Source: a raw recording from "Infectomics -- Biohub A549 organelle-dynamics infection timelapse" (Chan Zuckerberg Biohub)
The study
The archive films live A549 human lung adenocarcinoma cells carrying fluorescent reporters, uninfected or infected with Zika or dengue virus, pairing light-sheet fluorescence with label-free imaging. With this marker there are 45 dengue fields (five wells) and 9 uninfected fields (one well).

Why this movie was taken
It is one field of that systematic collection, not chosen for what it shows, and may be uneventful. Cells received dengue virus at MOI 5. Left panel: green, G3BP1 (cytosolic; gathers in stress granules); magenta, pAL40, a viral infection reporter. From general knowledge, not the record, such sensors are anchored in the endoplasmic reticulum and move into the nucleus once cut by the viral protease. Right panel: label-free phase of the same field, one plane. 67 frames, 30 min apart, 5 to 38 h after infection (taking the archive's hours post perturbation as the first frame); 0.227 µm per pixel. Fluorescence is a projection that may not span the whole cell depth, shown with gamma 0.7 and fixed contrast; the brightest parts can saturate. Bleaching, drift and focus are uncorrected. Fields of one well may overlap.

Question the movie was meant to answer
Do the distributions of G3BP1 and the infection reporter, and the cells' shape, change over time after exposure to dengue virus, and if so when and in which cells?

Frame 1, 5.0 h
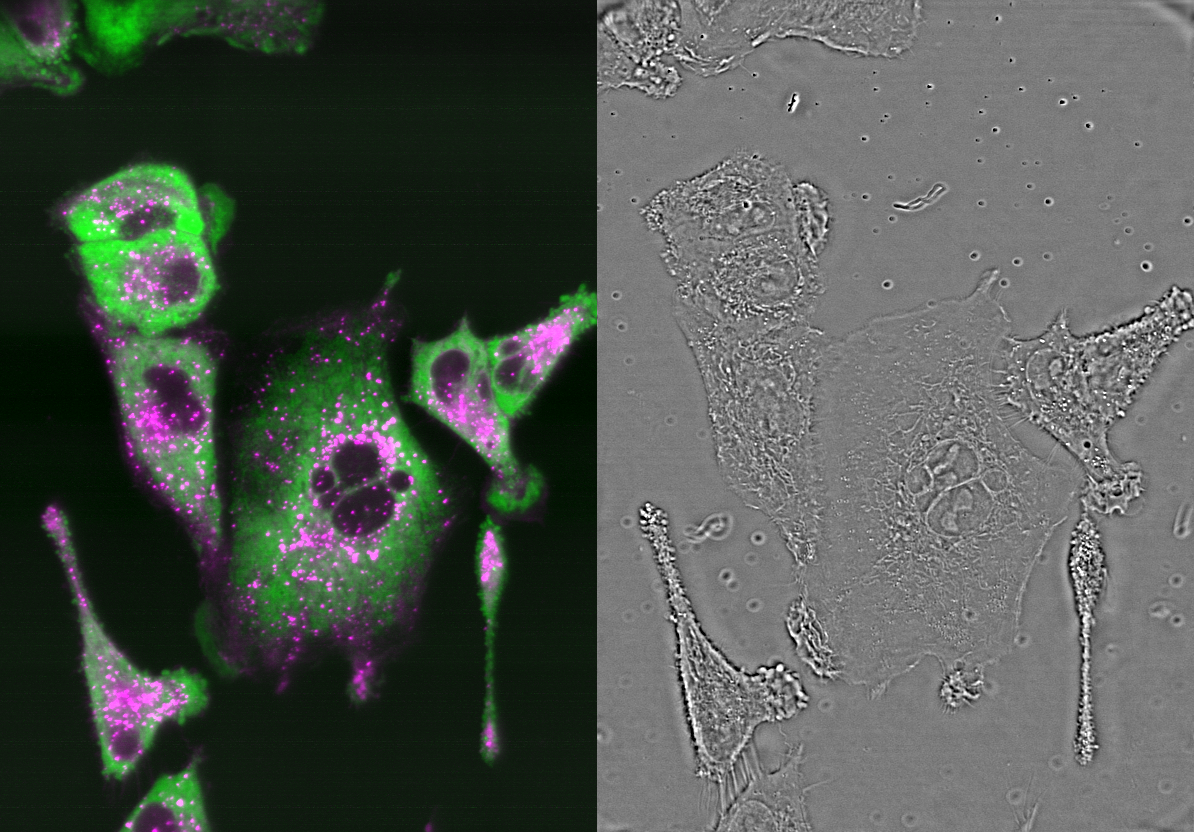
These A549 lung epithelial cells are being asked whether dengue virus has begun making its proteins, and whether they answer with a stress response. Dengue enters by endocytosis, and its RNA is translated at the endoplasmic reticulum into a polyprotein that the viral protease helps to cut. If pAL40 works like similar ER-anchored sensors, that protease would also free it to enter the nucleus (PMC12336820). G3BP1 is an RNA-binding protein that condenses with stalled mRNAs into stress granules when translation initiation is blocked; in other work dengue-infected cells lack these granules (PMC6613768).

At 5 h neither readout shows a response. G3BP1 is smooth throughout the cytoplasm and excluded from nuclei, with no clear granules, although its level differs between cells. The nuclei are also dark for pAL40; the few spots over them probably lie above or below in the projection. The brightest reporter sits in puncta, many beside the nucleus, which may be aggregates or reporter in lysosomes. A fainter haze through the cytoplasm and thin rims around several nuclei, clear in the giant cell, fit the expected anchoring in ER and nuclear envelope.

The cells are attached and varied in shape, from thin spindles to one very spread cell with two large nuclear bodies and several small ones, probably the product of an earlier faulty division. Dark nuclei cannot distinguish uninfected cells from early infection.

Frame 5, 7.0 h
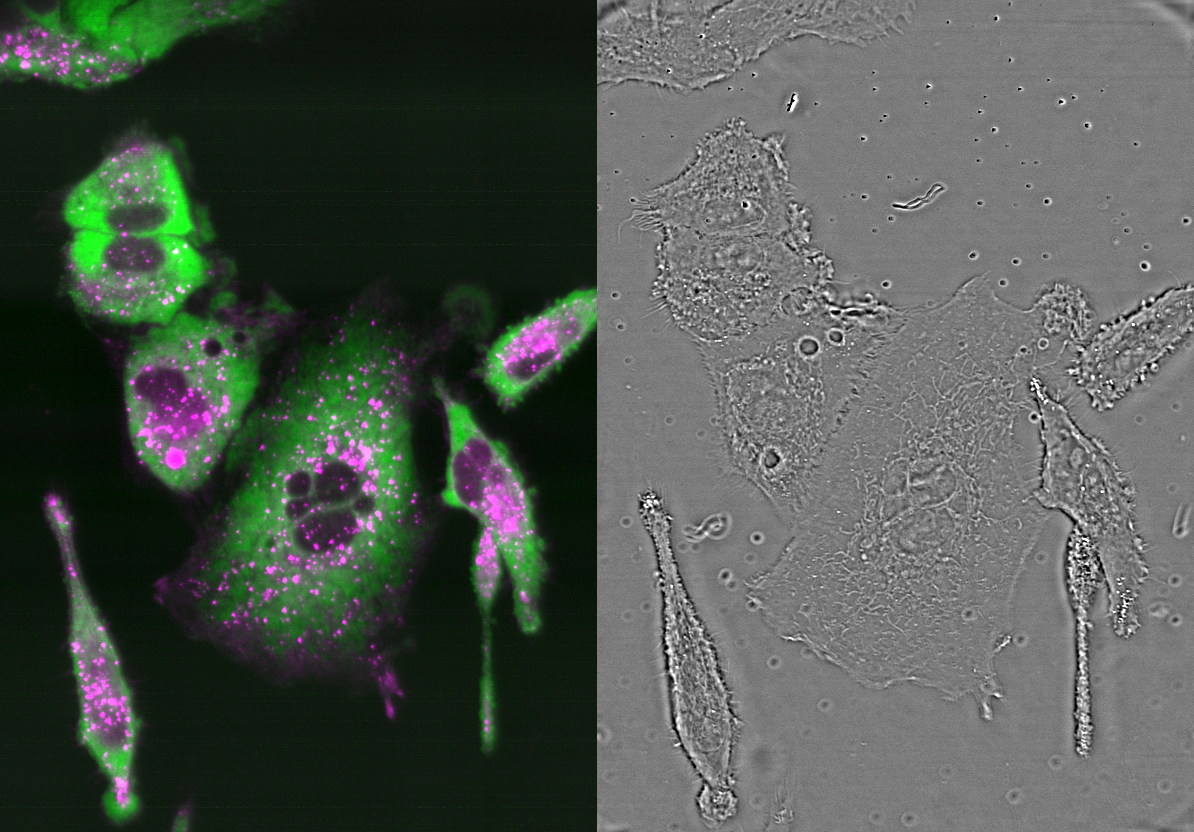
The cells are remodelling their edges and membranes, but still show neither stress granules nor clear protease activity. G3BP1 stays diffuse. A faint pAL40 haze over some nuclei is too weak to separate from reporter above or below them, and the giant cell's nuclei remain dark.

Between the bright pair and the giant cell, one cell withdraws its long tail and becomes compact. Rounded vacuoles appear in it. By 7 h, two near its ruffled edge exclude both markers, while another below the nucleus is filled with pAL40. The empty ones are probably macropinosomes, fluid-filled compartments made when ruffles fold back. The filled one may have fused with lysosomes holding reporter, modestly supporting the lysosomal reading of the puncta. Swollen endolysosomes would look similar, and neither requires infection.

In the giant cell, puncta have spread from their perinuclear collar, probably along microtubules. Elsewhere the lower spindle pulls in its side lobe within half an hour, and two touching neighbours separate, as motile A549 cells do.

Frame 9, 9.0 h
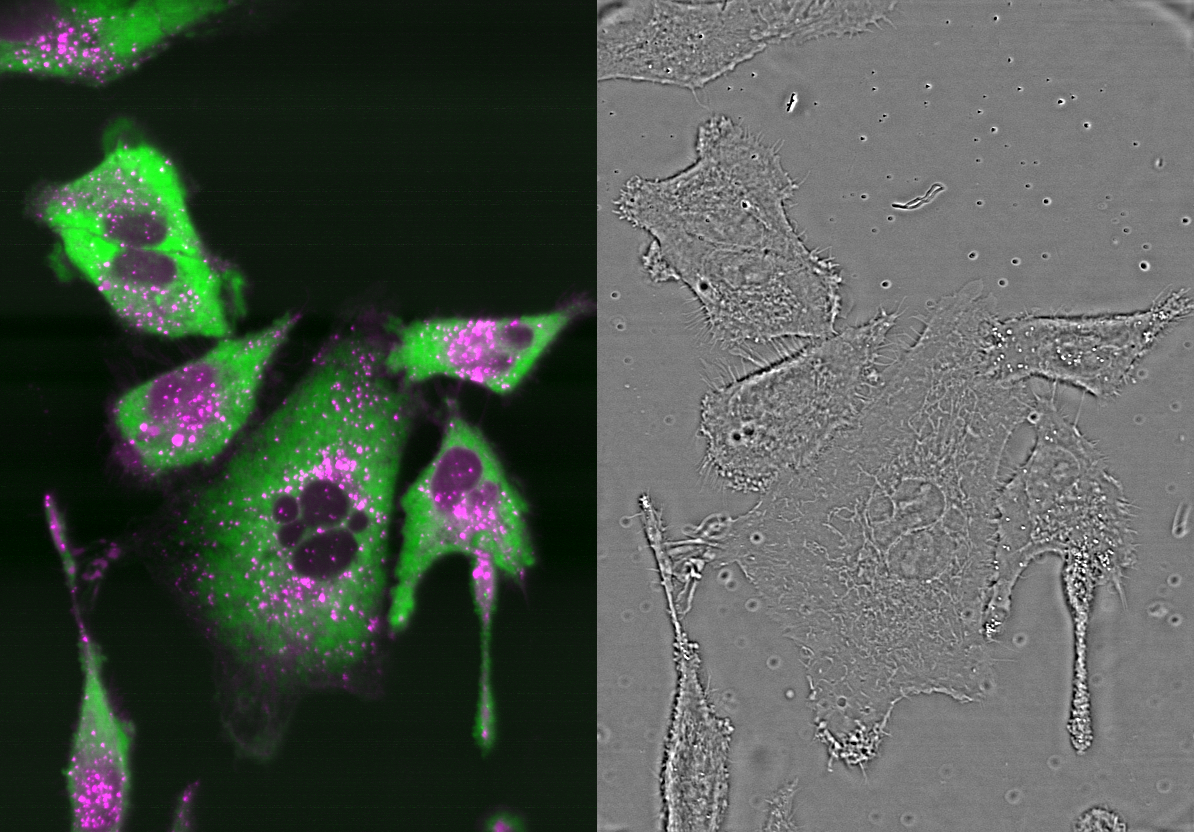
The cells keep migrating and ruffling, with no stress granules: G3BP1 remains diffuse, even in the bright pair. It also fills their thin ruffles, as soluble cytosolic protein would.

The vacuolated cell shifts its ruffling from the side facing the giant cell to the opposite edge. A marker-free vacuole appears beside the new ruffle at 8 h, supporting macropinocytosis. By 9 h, phase-visible vacuoles there roughly coincide with pAL40-filled bodies, consistent with maturation and lysosomal fusion, though individual vacuoles cannot be traced across half-hour gaps. The cell then polarizes, drawing out a pointed process.

Its nucleus, and that of the cell fanning out on the giant cell's other side, carry a diffuse pAL40 haze, while the giant cell's nuclei remain dark. The bright pair gives a better hint of early cleavage: from 8 h their nuclei are evenly filled, sharply edged and weakly brighter than the cytoplasm around them. Greater thickness alone would not put more reporter in the nucleus than beside it, but only a sustained rise would decide.

The lower spindle advances while its rear stays anchored and thins. The fanning neighbour spreads a broad front and pulls in its own short tail, sliding over the tip of a separate, thin spindle-like body that stays where it was; that body shows no nucleus and may be an anucleate fragment.

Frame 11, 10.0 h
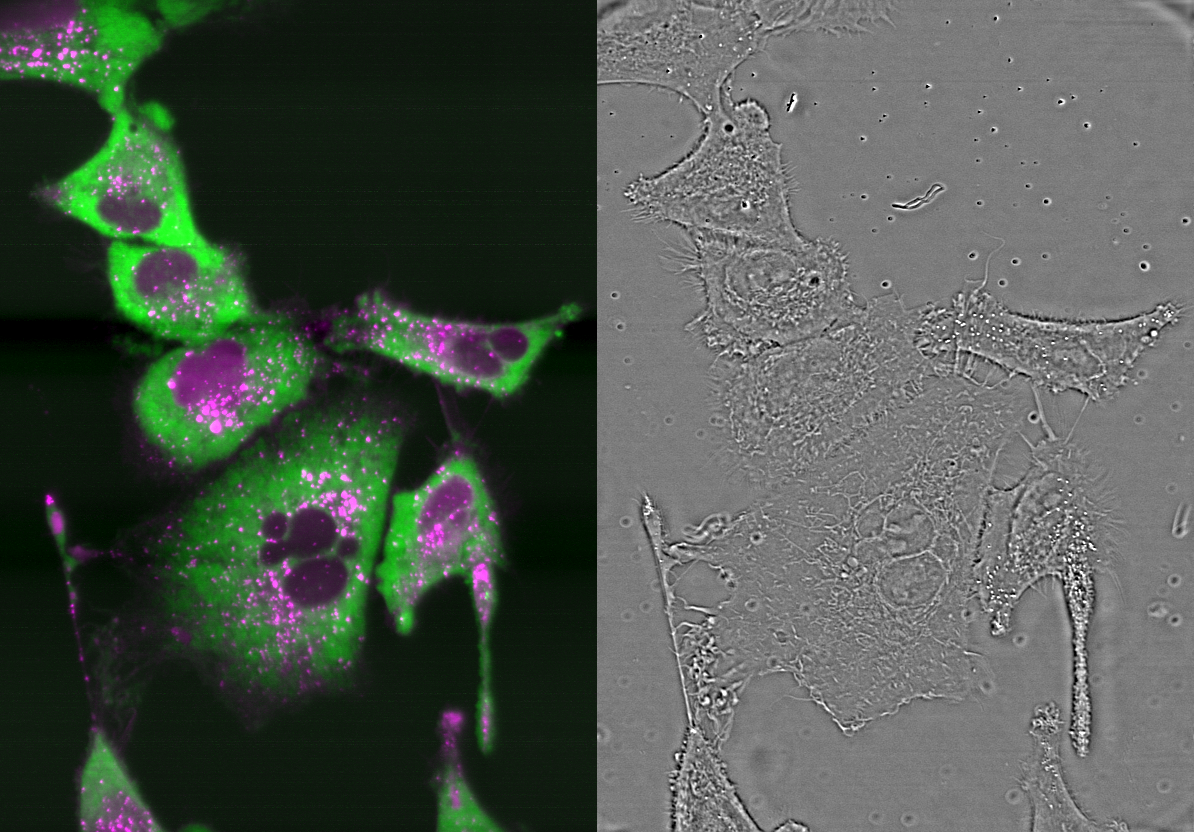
The cell between the bright pair and the giant cell now gives the strongest hint of protease activity. Its nucleus holds a more even pAL40 haze that strengthens from 9 to 10 h while the cell flattens, its pointed process broadening into a spread sheet. Flattening should put less cytoplasm over the nucleus, so thickness is a weaker explanation than before. Early cleavage is likely, though leakage of soluble reporter could still contribute. The fanning neighbour's nuclear haze also begins to rise, and the bright pair's nuclei stay weakly but clearly brighter than their cytoplasm, while the giant cell's nuclei stay dark.

The candidate cell's pAL40-filled bodies gather beside its nucleus, as maturing endolysosomes do when dynein carries them inward. The cell beyond the giant cell's tip does the reverse: its puncta spread into the end it is extending.

G3BP1 remains diffuse in all cells, without stress granules. The bright pair narrows its shared contact as the upper partner reaches the cell above, and the giant cell shifts its ruffling along its lower edge.

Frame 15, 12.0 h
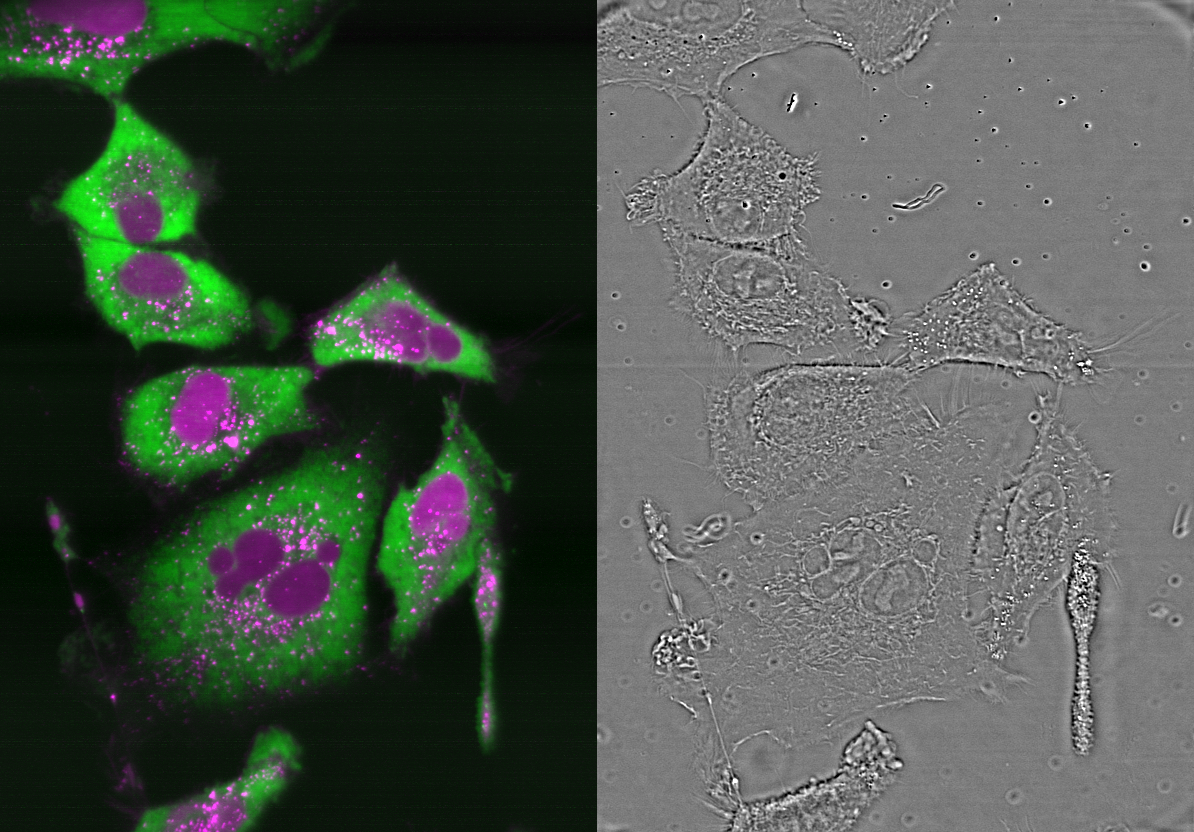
Dengue protease activity is now the best explanation for the reporter across this field: pAL40 accumulates in nuclei over two hours. The cell between the bright pair and the giant cell, and the fanning neighbour, show the strongest signal, their nuclei becoming evenly filled and sharply outlined. The bright pair's nuclei rise more weakly. Even the giant cell's nuclei, dark until about 10.5 h, brighten stepwise, the large bodies and small ones together, as expected if one cytoplasm supplies them all with freed reporter. Its thin, spread shape hardly changes, so thickness is a poor explanation.

The near-synchronous onset fits infection at MOI 5, with cell differences probably reflecting viral load or reporter level. Slow leakage or rising expression is a poor alternative, because uninfected cells of the same archive keep nuclei darker than their cytoplasm over these hours.

G3BP1 stays diffuse, so no stress granules accompany this rise. Cells still move normally: the cell beyond the giant cell's tip pulls in its far end, leaving thin retraction fibres.

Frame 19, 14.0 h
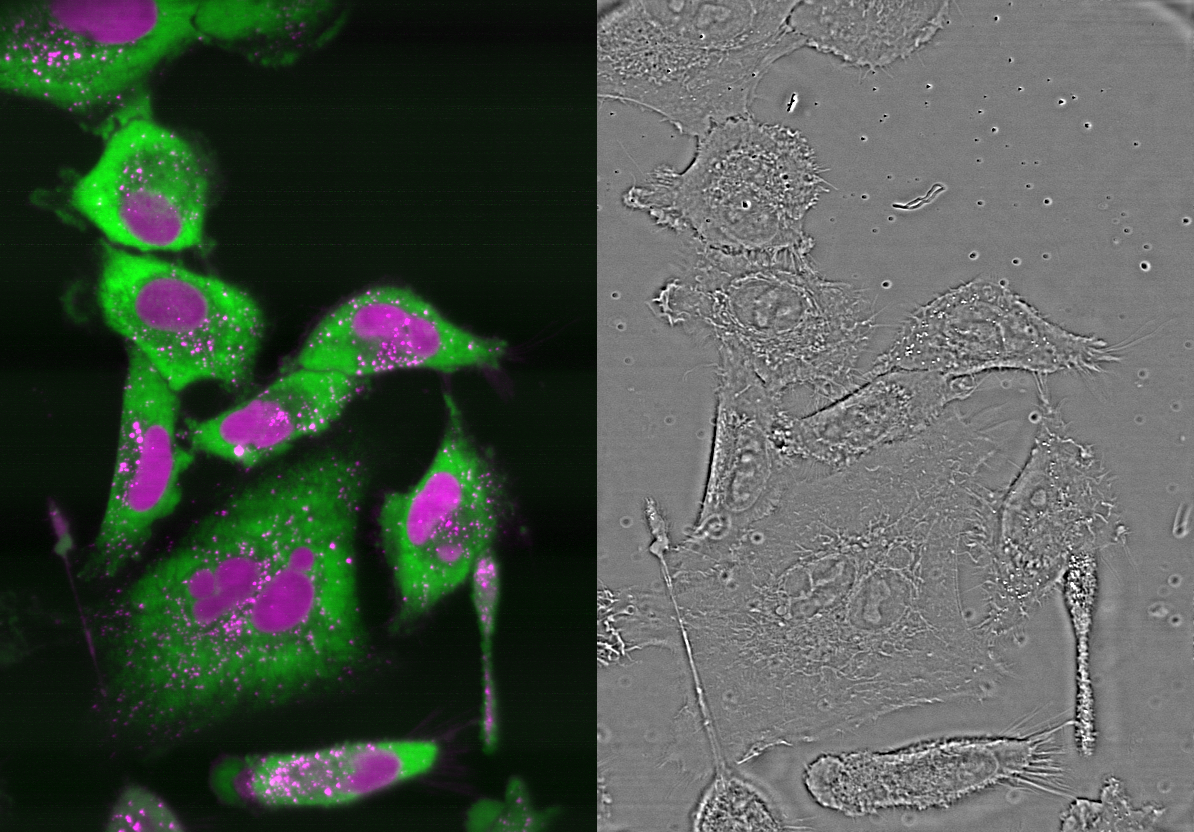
The strongest pAL40 cell now divides, so a high nuclear signal has not blocked the cell cycle. Between the bright pair and the giant cell, it rounds up by 12.5 h, leaving retraction fibres attached. Its nuclear outline vanishes and pAL40 spreads evenly through the G3BP1-filled cytoplasm, as expected when the nuclear envelope breaks down. At 13 h two separating daughters bleb vigorously, probably from cortical contraction during cytokinesis. By 13.5 h they are flattening, their reformed nuclei already refilled with pAL40.

This shows that the nuclear pool is soluble and quickly recaptured, probably by active import, whereas the puncta stay discrete and pass to both daughters. It fits cleaved reporter, though any soluble, nucleus-targeted form would behave alike.

The giant cell's nuclei keep brightening without division, so their rise is not a product of mitosis. G3BP1 forms no clear granules. At the field's lower edge, the spindle cell looks rounded with mixed markers by 14 h, possibly entering mitosis too.

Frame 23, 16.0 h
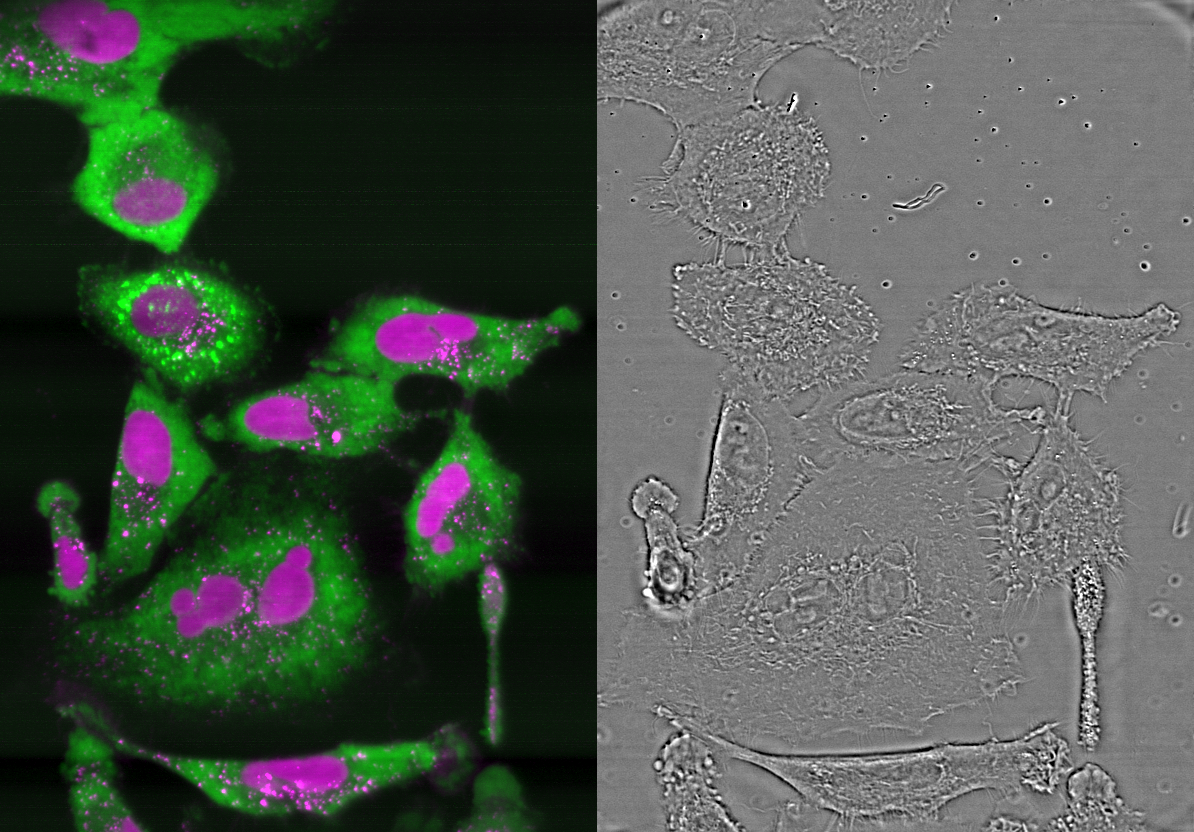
One infected cell now mounts a stress-granule response, the first in this field. In the lower partner of the bright pair, G3BP1 is still smooth at 14.5 h. By 15 h it has condensed into many bright cytoplasmic bodies and the diffuse pool has dimmed, so existing protein was probably redistributed. The granules persist to 16 h, crowding around the nucleus, and are separate from most pAL40 puncta. A likely trigger is PKR sensing viral double-stranded RNA and stalling translation through eIF2α, though neither is visible and another stress could act the same way.

Its upper partner, also rich in G3BP1, stays diffuse, so high G3BP1 alone is not sufficient. Cells with brighter nuclear pAL40 also lack granules; perhaps the virus suppresses the response there, but one cell cannot show this.

Nuclear pAL40 keeps rising elsewhere. The rounded cell at the lower edge probably divides: a smaller round body keeps its tail at 14.5 h, has a pAL40-filled nucleus by 15 h, and by 16 h a second pAL40-positive cell spreads beside it. In the fanning neighbour, the small nuclear body empties of pAL40 at 14.5 h and largely refills within an hour while the main nucleus stays full, as a brief rupture of its envelope would produce.

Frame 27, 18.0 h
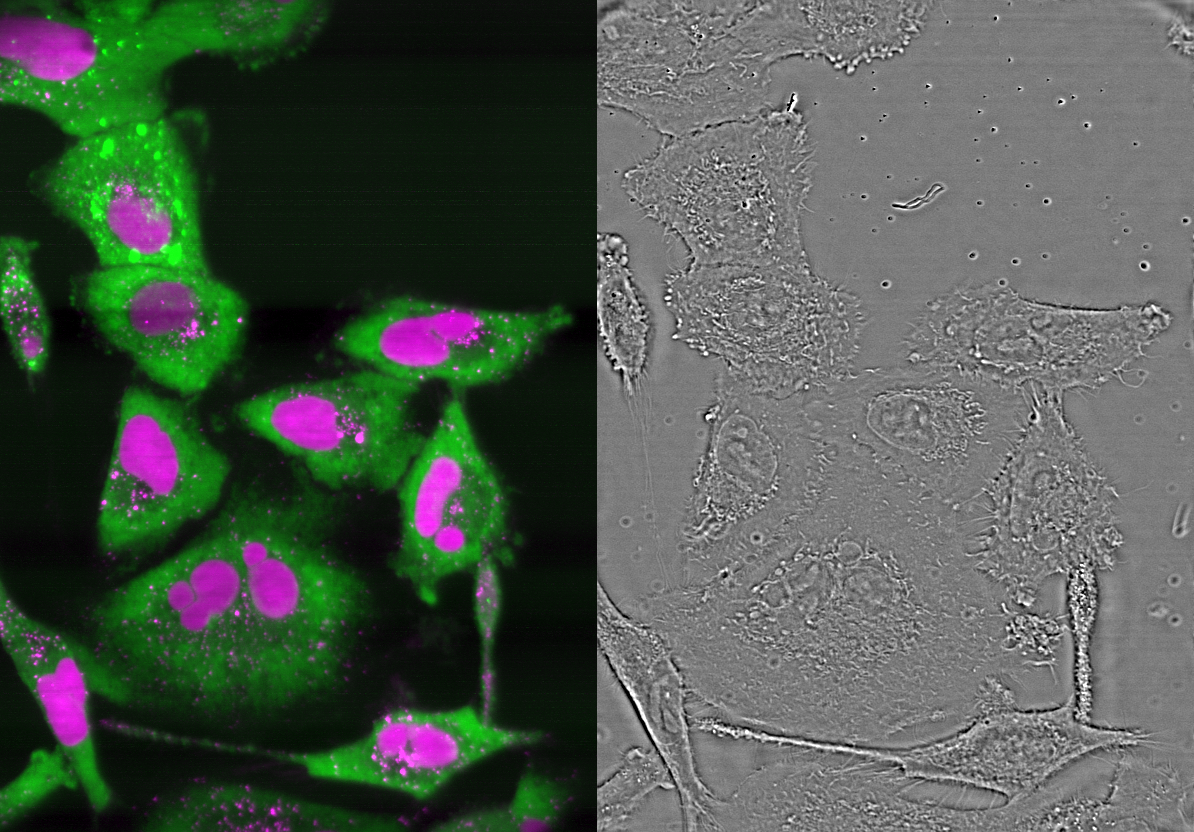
The stress-granule response proves reversible and runs on a separate clock in each cell. In the lower partner of the bright pair, granules still fill the cytoplasm at 16.5 h but are gone by 17 h. Smooth G3BP1 returns, so the condensates probably dissolved as translation recovered, after roughly two hours. The upper partner stays diffuse until 17.5 h, then by 18 h forms fewer, larger G3BP1 bodies. The cell above it carries a few smaller ones from 16.5 h. This pattern resembles the stress-granule cycling described in hepatitis C infection, where eIF2α phosphorylation is reversed by GADD34 and protein phosphatase 1 (PMC4996823); here that mechanism is a guess, and a second cycle has not been seen.

The upper partner's earlier lack of granules was therefore a matter of timing. Granules beside a strongly pAL40-filled nucleus in the top cell also weaken the idea that high protease signal excludes them.

Elsewhere nuclear pAL40 remains high, approaching saturation, while G3BP1 stays diffuse.

